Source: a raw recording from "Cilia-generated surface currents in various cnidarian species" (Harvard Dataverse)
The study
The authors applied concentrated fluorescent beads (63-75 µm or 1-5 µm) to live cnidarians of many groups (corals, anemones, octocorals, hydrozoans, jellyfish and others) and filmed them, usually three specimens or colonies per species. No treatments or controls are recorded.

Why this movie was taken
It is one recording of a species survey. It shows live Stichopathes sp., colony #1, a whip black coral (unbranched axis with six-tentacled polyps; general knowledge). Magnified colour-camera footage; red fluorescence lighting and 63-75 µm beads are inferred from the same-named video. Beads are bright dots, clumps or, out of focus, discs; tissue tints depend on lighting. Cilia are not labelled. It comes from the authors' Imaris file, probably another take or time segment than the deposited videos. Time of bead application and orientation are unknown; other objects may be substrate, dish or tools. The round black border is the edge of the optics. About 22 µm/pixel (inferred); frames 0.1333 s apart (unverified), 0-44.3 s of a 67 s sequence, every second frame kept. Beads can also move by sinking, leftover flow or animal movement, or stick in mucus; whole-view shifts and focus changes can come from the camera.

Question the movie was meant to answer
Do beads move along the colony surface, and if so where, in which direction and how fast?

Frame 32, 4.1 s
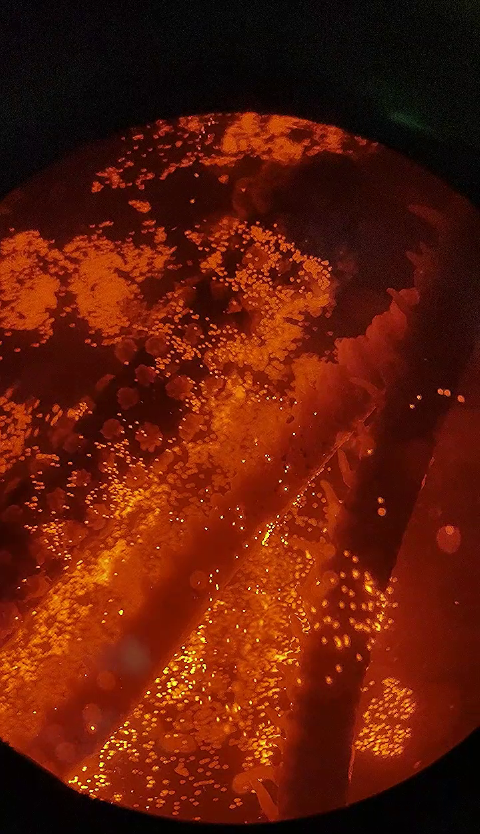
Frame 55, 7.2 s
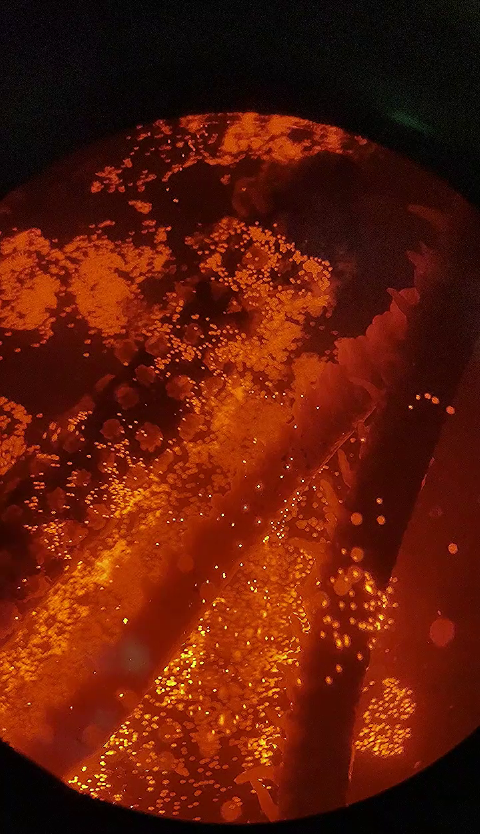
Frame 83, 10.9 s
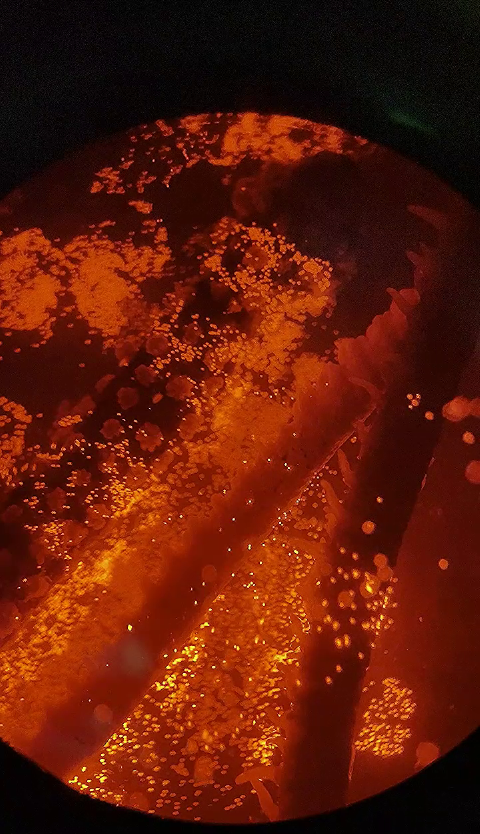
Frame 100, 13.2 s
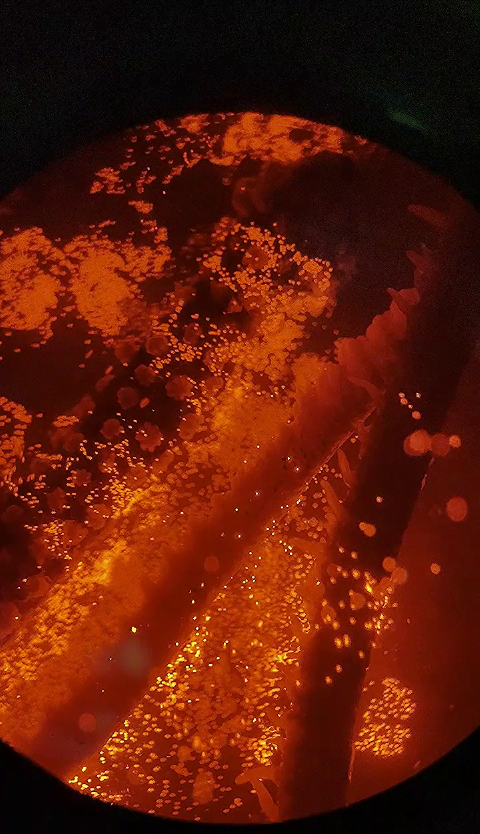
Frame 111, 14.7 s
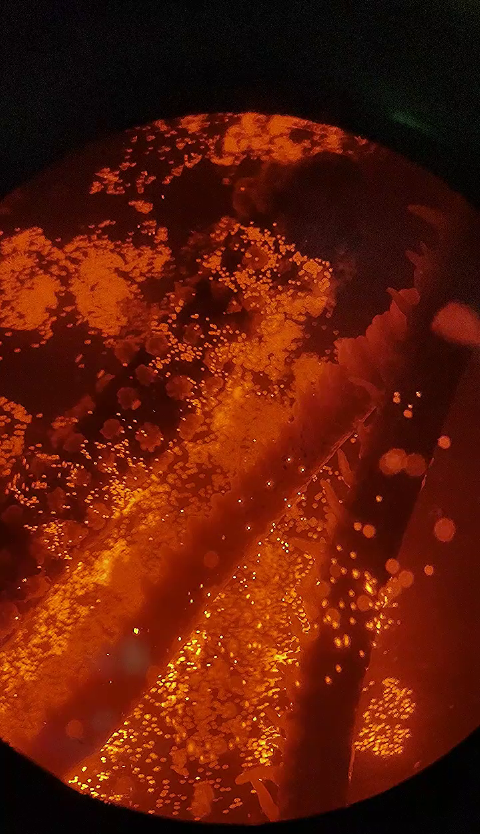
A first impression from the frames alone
The tentacle row looks like a divergence line: beads leave it in both directions. Sharp beads leave this margin into the gap and cross toward the diagonal strand's bare edge (notes 5, 8, 10, 13). Over the same period, blurred discs appear at the margin (about 4-7 s and again from 27-30 s) and cross the stem the opposite way. The notes treat these as separate layers. Seen together, water is moving away from the polyp row on both sides, so by continuity it must be supplied from above, from below or along the row. Inference: polyps or tentacle cilia may draw water vertically through the row and expel it sideways, which would renew food water without any tentacle movement. Two unrelated bulk layers could look the same.

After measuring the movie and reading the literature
Opposite drifts beside coral polyps, not a fountain
In one recording of a black coral, sharp beads drift one way and blurred, probably higher, beads drift the other way beside part of the tentacle row, but further along the row beads come in from both sides, so the row is not a simple line of outflow, and the cause was not tested.

The missing tests come first. Bead height, ciliary arrest and an inert-rod control cannot be obtained from these data, and the pattern appeared in 0 of 3 other movies.

In this one recording, water beside part of a black coral's tentacle row does move in opposite directions on its two sides. At y 620-700, 84-85% of moving sharp-bead tracks in the gap go left at 3-4 px/s, about 70-100 um/s on the inferred scale (179 band entries). Over the stem, blurred discs go right, 80-93% of tracks nearest the row. The camera is steady.

The row as a whole is not a line of divergence. At y 460-540, 87% of 93 gap tracks head toward the row. At y 380-460, 81% of 21 sharp tracks over the stem do too, and so do the few largest discs. Water therefore has an in-plane supply, and continuity does not require a vertical draw through the polyps. Three further measurements weaken the claim: sharp beads within 30 px of the row at y 620-700 show no net flow, the leftward stream weakens in the last third, and a detector including near-still beads gives gap medians of only 0 to -2.8 px/s. The discs' sudden appearance is partly contrast; they are faintly visible over the gap first.

My best reading, at 0.45, is circulations either side of the row, at different heights, overlapping in projection. Gap beads leave toward the neighbouring strand, and others run from there along its bare edge back to the row. But no bead was tracked in and out again. One large disc looks as if it makes a U-turn, unproven because it fades. Unrelated bulk layers are nearly as likely, at 0.35, since bulk streams dominate all three other takes, including the same colony at nearly the same framing.

All 14 of 14 long disc tracks that cross from the row to the stem become more blurred. Because they overlie the stem they are probably rising, which for beads of density 1.09 would need upward water. That is inference: blur was not calibrated, and early radii may be biased by the bright gap.

The source paper describes flow along the stalk branching to the polyps and lists Stichopathes in a map of converging and diverging flow, which I could not view. The nearest work, PMC13319206, already shows cilia-driven flow up to the mouth and sideways to the tentacles, with counter-rotating vortices, in Stichopathes. What is left is a possible larger-scale case, seen once, cause untested.

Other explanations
1. Unrelated bulk layers passing over each other (leftover, thermal or other bulk circulation): 0.35. For: 3 of 3 other takes show bulk streams across the row; the layers differ in focus; no bead was tracked through a complete turn. Against: sharp gap beads follow curved, edge-bound paths; in the paper imaging began once water had settled, which does not exclude leftover flow.

2. First reader's reading (vertical draw through the row, expelled both ways): 0.12. For: opposite drifts at y 560-760; 14 of 14 discs grow more blurred. Against: inflow from both sides at y 380-540, so an in-plane supply exists; no net sharp-bead flow right at the line; 0 of 3 repeats.

3. Visibility: discs become easier to see when they pass onto the dark stem. It explains where they seem to appear, not their motion; 0.03 as the whole explanation.

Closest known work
PMC13319206 (opened), nearest: Stichopathes sp., micro-PIV and ciliary inhibitor. Same: large vortices on the polyp-bearing side, flow up to the mouth then sideways to the tentacles, counter-rotating vortices between neighbouring polyps. Differs: 0.53 mm vortices at single polyps. Left as new here: only possible millimetre-scale circulations either side of a row, in one recording, with no ciliary test.
PMC13111671 (opened): source paper; stalk-to-tentacle currents and FTLE maps.
PMC7200650 (opening only): ciliary vortices in Porites lutea with arrested-cilia comparison.
PMC12377810 (opening only): inflow balancing ejected flow in pulsating corals, driven by pulsation.

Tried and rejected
- Divergence along the whole row: rejected.
- Drift, repeated frames, brightness change: rejected.
- Discs originating exactly at the tentacles: weakened.
- Projection: time-coded projections only guided the search; directions come from frame-by-frame tracks. Keeping every second frame and shrinking could lose fast beads but not reverse directions. Flattening different heights into one image can, however, create the apparent divergence line.
- Pooling over time hides the late weakening of the leftward flow.
- My earlier wording that a small bead turned back from the row: narrowed; it ends nearer the row.
- Automatic following of the large disc failed. First four-movie run returned nothing, rerun smaller.
- Blur could not be calibrated to height; overlapping discs add error to radii.

